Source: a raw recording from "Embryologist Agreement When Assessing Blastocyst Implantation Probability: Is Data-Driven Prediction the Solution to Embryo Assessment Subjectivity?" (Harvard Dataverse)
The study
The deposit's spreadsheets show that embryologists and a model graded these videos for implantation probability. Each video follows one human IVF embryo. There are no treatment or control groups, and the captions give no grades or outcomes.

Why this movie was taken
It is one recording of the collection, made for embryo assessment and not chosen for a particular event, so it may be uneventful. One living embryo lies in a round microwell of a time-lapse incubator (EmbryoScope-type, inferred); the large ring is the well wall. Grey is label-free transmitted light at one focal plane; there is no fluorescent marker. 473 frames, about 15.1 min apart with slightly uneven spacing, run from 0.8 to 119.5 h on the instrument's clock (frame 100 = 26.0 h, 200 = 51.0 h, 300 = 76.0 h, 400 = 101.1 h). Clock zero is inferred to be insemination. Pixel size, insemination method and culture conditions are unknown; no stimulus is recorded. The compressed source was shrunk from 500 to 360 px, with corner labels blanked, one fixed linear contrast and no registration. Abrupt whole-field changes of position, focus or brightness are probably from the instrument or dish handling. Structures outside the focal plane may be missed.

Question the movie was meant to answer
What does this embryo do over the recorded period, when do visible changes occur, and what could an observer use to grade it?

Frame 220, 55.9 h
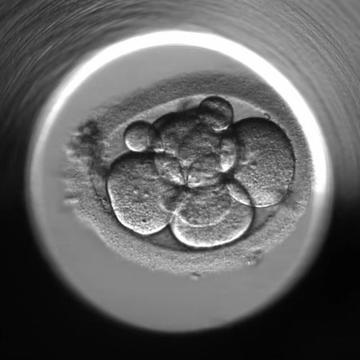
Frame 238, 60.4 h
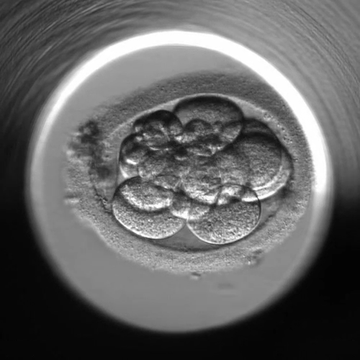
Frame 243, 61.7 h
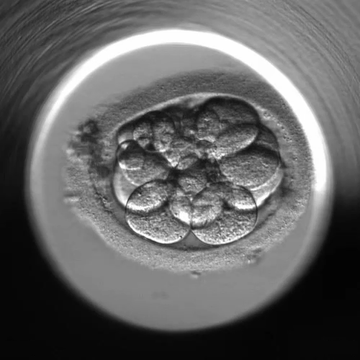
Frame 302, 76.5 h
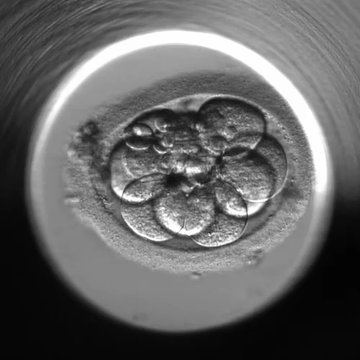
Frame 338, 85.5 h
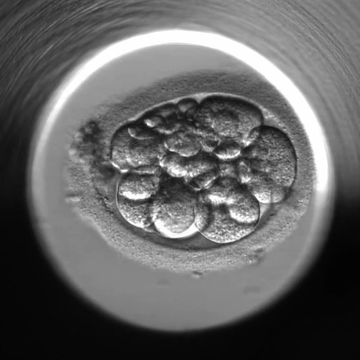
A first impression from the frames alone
The side that fragmented at 48 h is the side later excluded from compaction. Seen: small unequal bodies gather on the upper-left side at 48.1 to 51.6 h, remain there at 61.7 to 82.0 h, and rounded bodies still lie outside the compacted mass there at 102.4 to 109.2 h and to its left at 119.5 h. Inference: exclusion could be the late outcome of one defective branch, so adhesion failure may be inherited by lineage and not spread at random. Elsewhere, excluded cells are often chromosomally abnormal. The notes record the two phases but do not trace the spatial link. Cells move and overlap, so location alone does not prove descent.

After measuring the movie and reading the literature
Early fragments stay put and are left out
In one human embryo a cluster of small pieces formed at about two days stays on the same side and lies outside when the cells pull together at four days, but most of the pieces and cells left out by then lie elsewhere, so this looks like ordinary incomplete compaction after an abnormal first division.

The tests that would establish descent are missing, and the test of one-sidedness went against the idea. There is no unbroken track from the 48 h fragments to the bodies outside the morula, and only 3 of 7, 4 of 9 and 3 of 9 outside bodies lie in the upper-left quadrant at frames 406, 430 and 438, with no detected clustering by angle. Those marks are few, by eye and unblinded.

What is seen is narrower. A furrow forms at frames 111-114, and by 115 (about 29.5 h) the upper cell has also split, giving three blastomeres. Two divide at 159-161. The left one loses its smooth outline at 166-172 and withdraws, and by 180-189 blebbing pieces occupy its site. Descent is inferred: cells overlap at 173-180, and small blebs lay at the top from about 31-33 h.

Small bodies remain at the upper left in the frames sampled through 384 and become a chain outside the compacted mass at 400-438. Flow tracking from 414 back to 330 supports this for 1 of 3 chain bodies, which returns within 3.1 px; the other two return 19.0 and 11.9 px off. Two unrelated seeds locked onto background with low error, so a low error is necessary and not sufficient.

Exclusion also occurs elsewhere. Right-edge blebs arise at 394-406 during compaction. A full-sized left cell protrudes at 405-430 and, by eye, continues a pale cell that seems to come from the unfragmented lower-left blastomere at 230-244. Its track error was 9.1 px, so this comes close to the reader's refuting case without settling it.

Of three other embryos, one matches loosely and two do not. An oval zona trapping loose debris could give the same persistence. Single-plane projection may make bodies at different depths share a sector; averaging was not used, and repeated frames and the stage jump do not explain the chain.

Cause, adhesion failure, ploidy and inheritance are untested. The record is silent; the source paper was not found. The nearest paper opened, PMC5132229, already reports that most daughters of direct unequal cleavage are left out of the embryo proper. Others link irregular division with partial compaction and with chromosome-poor excluded clones. Seven searches found no paper matching fragment side to exclusion side. What remains new is one embryo's shared side, partly tracked: an ordinary new case of a known kind.

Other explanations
1. Passive trapping (about 0.5 as main reason for the shared side; compatible with the best explanation). Loose pieces are held in the narrow upper-left end of an oval zona. For: oval zona and a persistent cluster, fragments also stay put in MWRQ_1163. Against: bodies move, b1 by about 22 px over 396-414. Not tested directly.
2. One defective branch gives all excluded bodies (about 0.08). For: the late left blastomere of the three probably fragments. Against: outside bodies elsewhere and a whole cell of probable lower-left origin. A branch giving only the upper-left small bodies remains open.
3. Exclusion unrelated to early fragmentation, side shared by chance (about 0.2). For: no detected angular clustering, 2 of 3 other embryos do not match. Against: the upper-left cluster appears to become the chain, with one body tracked.
4. Focus, overlap or stage artefact as the whole finding (below 0.05). Stage jump is small and bodies are sharp on both sides of it; depth overlap could exaggerate the spatial match.

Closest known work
Nearest: PMC5132229 (opened, selected passages). In 21,261 embryos it reports that most daughters of direct unequal cleavage did not take part in the embryo proper and were visibly excluded; its S2 Video caption gives extruded daughters at 4 o'clock. Same: abnormal early division to exclusion, with position in an example. Differs: no fragment cluster followed by side. What is left as new here: one embryo's shared side, with 1 of 3 chain bodies tracked for part of the interval.
PMC9883889 (opened): defines exclusion and extrusion; exclusion goes with more irregular and chaotic divisions, whose cells may fragment or be excluded. Relays Lagalla 2017 (not opened): excluded cells 38.5% aneuploid, 46.2% degraded, 15.4% euploid. No spatial tracing.
PMC10772106 (opened, passages): 835 blastocysts; states that all embryos with anomalous early cleavage gave partially compacted morulae; proposes self-correction. No position.
PMC5575028 (opened, passages): tripolar mitosis yields sub-diploid clones; excluded cells have reduced, related chromosome sets. No side tracing.
PMC10544495 (opened, passages): says early chaotic aneuploid cells are often excluded at compaction.
PMC10875028, PMC8356461, PMC13124717, PMC13059644: search openings only.

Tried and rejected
Backward flow 414 to 330: passed for b1 (3.1 px), failed for b2 (19.0) and b3 (11.9), poor for b4 (8.4), left cell 9.1, lower-left cell 7.4. Seeds 'pale' and 'R1' locked on background and were discarded. No track attempted across 216-243. Angular clustering: not detected in 3 of 3 frames. Side match in other embryos: absent in 2 of 3, partial in 1. Repeated frames and stage jump as artefact: rejected. Measured side correlation, multi-plane lineage and sequencing: not possible here.

